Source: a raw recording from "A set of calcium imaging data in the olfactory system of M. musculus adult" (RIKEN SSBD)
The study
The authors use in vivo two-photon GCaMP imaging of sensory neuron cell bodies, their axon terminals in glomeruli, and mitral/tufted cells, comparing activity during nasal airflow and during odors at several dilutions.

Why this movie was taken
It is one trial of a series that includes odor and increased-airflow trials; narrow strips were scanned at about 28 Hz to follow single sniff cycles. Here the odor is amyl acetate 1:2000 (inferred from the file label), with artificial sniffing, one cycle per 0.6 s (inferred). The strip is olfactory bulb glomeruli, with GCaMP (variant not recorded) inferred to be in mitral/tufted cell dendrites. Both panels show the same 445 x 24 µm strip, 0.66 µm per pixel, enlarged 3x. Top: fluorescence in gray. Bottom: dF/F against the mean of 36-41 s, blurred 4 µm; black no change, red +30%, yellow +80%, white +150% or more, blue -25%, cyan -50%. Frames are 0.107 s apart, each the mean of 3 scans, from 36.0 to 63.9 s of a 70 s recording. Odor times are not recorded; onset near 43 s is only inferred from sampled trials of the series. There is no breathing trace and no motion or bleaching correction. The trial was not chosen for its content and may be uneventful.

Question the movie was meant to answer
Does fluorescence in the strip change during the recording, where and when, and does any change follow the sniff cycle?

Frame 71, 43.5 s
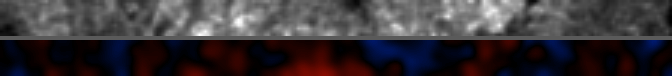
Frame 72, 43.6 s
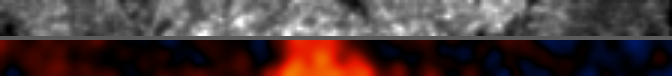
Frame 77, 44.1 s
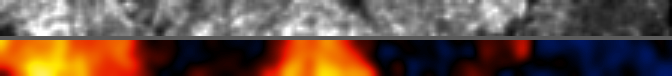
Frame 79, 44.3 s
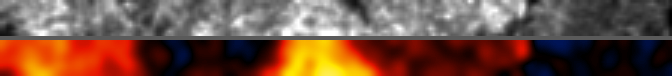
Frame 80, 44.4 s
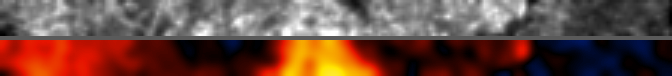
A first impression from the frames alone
A whole glomerulus-sized group answers stimulus onset once, then ignores about 18 further odor sniffs. Seen: the group starts about 0.2 s after the first odor-driven glomerulus, reaches 44-66% near 44.1 s and is back at its mean by about 45.1 s. It shows no second pulse, although the neighbouring unit pulses on every sniff until about 55.2 s. Notes: a sister airflow trial gave a similar transient about half as large. Inference: these tufts may report a change in flow or odor rather than its presence. Fast receptor adaptation, strong feedback inhibition or a stimulus-gated shunt could each produce this. Full silencing within two sniffs, beside a unit that adapts slowly, shows two very different temporal filters about 100 µm apart.

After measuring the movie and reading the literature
One brain relay patch answers only stimulus onset
In two recordings from a mouse's olfactory bulb, one with an odor and one with stronger airflow, the same patch of nerve-cell branches lit up briefly at the start and then gave no further clear response, while in the odor recording a patch about 100 µm away pulsed with nearly every sniff.

What cannot be tested here comes first. There is no flow or odor trace, no image of the sensory terminals, no repeat of the odor trial and no other dilution. The cause of this response is therefore open.

What is seen is clear. The left 90 µm of the strip, about one glomerulus wide and cut by the field edge, brightens at stimulus onset. It starts about 0.1 s after the central odor-driven glomerulus, reaches +53% on the display scale at 44.1 s, and is back at baseline by 45.1 s. Deconvolved, it received one drive lasting about one sniff. The central glomerulus gives 17 more sniff pulses, during which the left unit never exceeds 6% of its peak. It does not respond at stimulus end. In the one other movie offered, with raised airflow, the same columns respond at the same time at about half the size. The count is 2 of 2 movies, one unit, one field.

The processing did not produce it. Averaging three scans and 4 µm blur cannot create a one-second event in one place; the grey panel shows it as well as the colour panel. Registering the frames leaves the peak unchanged, and the measured shifts alone would give under 1%. Absolute percentages depend on an unknown black level, and the excerpt (36-64 s) omits the rest of the recording.

Several measurements go against a strict 'answers once' reading. The airflow trial has a second drive of about 20%, and a tiny sniff-frequency signal just above noise remains during odor. A weak clean-air rhythm in the unit falls during the airflow stimulus, but the fall is not clean in the odor trial, so I no longer claim it generally. Regions that follow airflow overshoot at onset in the airflow trial and rise briefly, about 4 SD, in the odor trial. This makes a short pressure or flow step at the valve a serious rival.

My preferred explanation, at about 45%, is that sensory input adapts almost fully after one sniff and the mitral/tufted signal follows it (inference; the link is published in PMC8059884). A brief delivery step is about 30%, and bulbar inhibition about 20%, since output can adapt with stable input (PMC8474650).

Onset-transient glomeruli beside sustained ones are already reported (PMC8059884). What is left as new is a single unit with an onset-only response to both odor and airflow. The source paper could not be opened and may plot it.

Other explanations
1) A brief onset component in the stimulus itself (valve pressure step, flow overshoot, puff of residual odor), about 30%, raised after the last test. For: in the airflow trial the airflow-following regions overshoot at onset (mid-right cycle mean 0.243 at 43.8 s, then 0.12-0.17; far-right 0.243, then 0.07-0.13); in the odor trial mid-right rises to 0.061 at 43.8 s, about 4 pre-stimulus cycle SD, beginning by 42.6-43.2 s and gone by 45 s, matching L's duration. The same unit answers both stimuli. Against: airflow followers stay raised for about 10 s in the airflow trial, so L must still filter strongly there.
2) Bulbar inhibition, about 20%. For: rhythm in L falls during the airflow stimulus; far-right region is depressed and its rhythm halved during odor (0.071 to 0.035). Against: L hardly falls below baseline in the odor trial, and far-right is excited in the airflow trial, so one common surround inhibition does not explain both.
3) Movement or focus: in-plane movement rejected (motion-only signal <=0.009), <2%; a change along z that reverses in 1.5 s cannot be tested directly but would have to spare the neighbouring gap.
4) Spontaneous event: <1%; same time and place in 2 of 2 movies, 0 of 243 other frames.
5) Cell label: mitral/tufted is inferred; juxtaglomerular cells with ON bursts are known (PMC3578271). Not excluded; can coexist with any of the above.

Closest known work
Nearest: PMC8059884 (opened). Same: mouse mitral/tufted glomerular signals over repeated inhalations, with 'transient increases that occurred immediately after odorant onset' beside sustained inhalation-locked patterns, differing between glomeruli for one odorant. Differs: glutamate sensor for that statement, 2-4 s odor, and no onset-only response to an airflow step in the passages read. What is left as new: only that one unit gives an onset-only response to both odor and an airflow step, 1 unit in 2 movies.
PMC8474650 (opened): output adapts across odor pulses while input is stable; on, on/off, off and suppressed glomeruli. Differs: pulses, not sniffs.
PMC3578271 (opened): juxtaglomerular ON, OFF and inhibited cells; earlier onset bursts. Differs: cell class, 2 s pulses.
PMC7198493 (opened): OMP-lacking sensory neurons silenced after a burst by repeated odor or mechanical puffs. Differs: slice, knockout; heterozygous controls keep firing.
PMC6768483 (opened), PMC11908152 (opened): no onset-only airflow unit in passages read. PMC3027679 (opened): no passage matched, so not used.
PMC6666444 (Lecoq 2009, peripheral adaptation at high concentration): not openable.

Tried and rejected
- My first report said the clean-air rhythm of L falls to near zero in both trials (p = 0.002 each). That test took its phase partly from the data it then compared. With the phase taken from the pre-stimulus period only, stimulus versus post is p = 0.047 (odor) and p = 0.086 (airflow); phase-free windows overlap in the odor trial. Half-regions were also not significant in 2 of 4 cases. Claim withdrawn as a general one; p values are single-trial.
- My first report said airflow followers show no onset step in the odor trial: wrong, mid-right rises about 4 SD briefly.
- Motion as cause: rejected by registration and motion-only control.
- Slow indicator hiding repeated pulses: rejected; deconvolution recovers G's pulses but one main pulse in L.
- Offset response: absent. Common lateral inhibition: weakened.
- First registration script failed on a library argument.

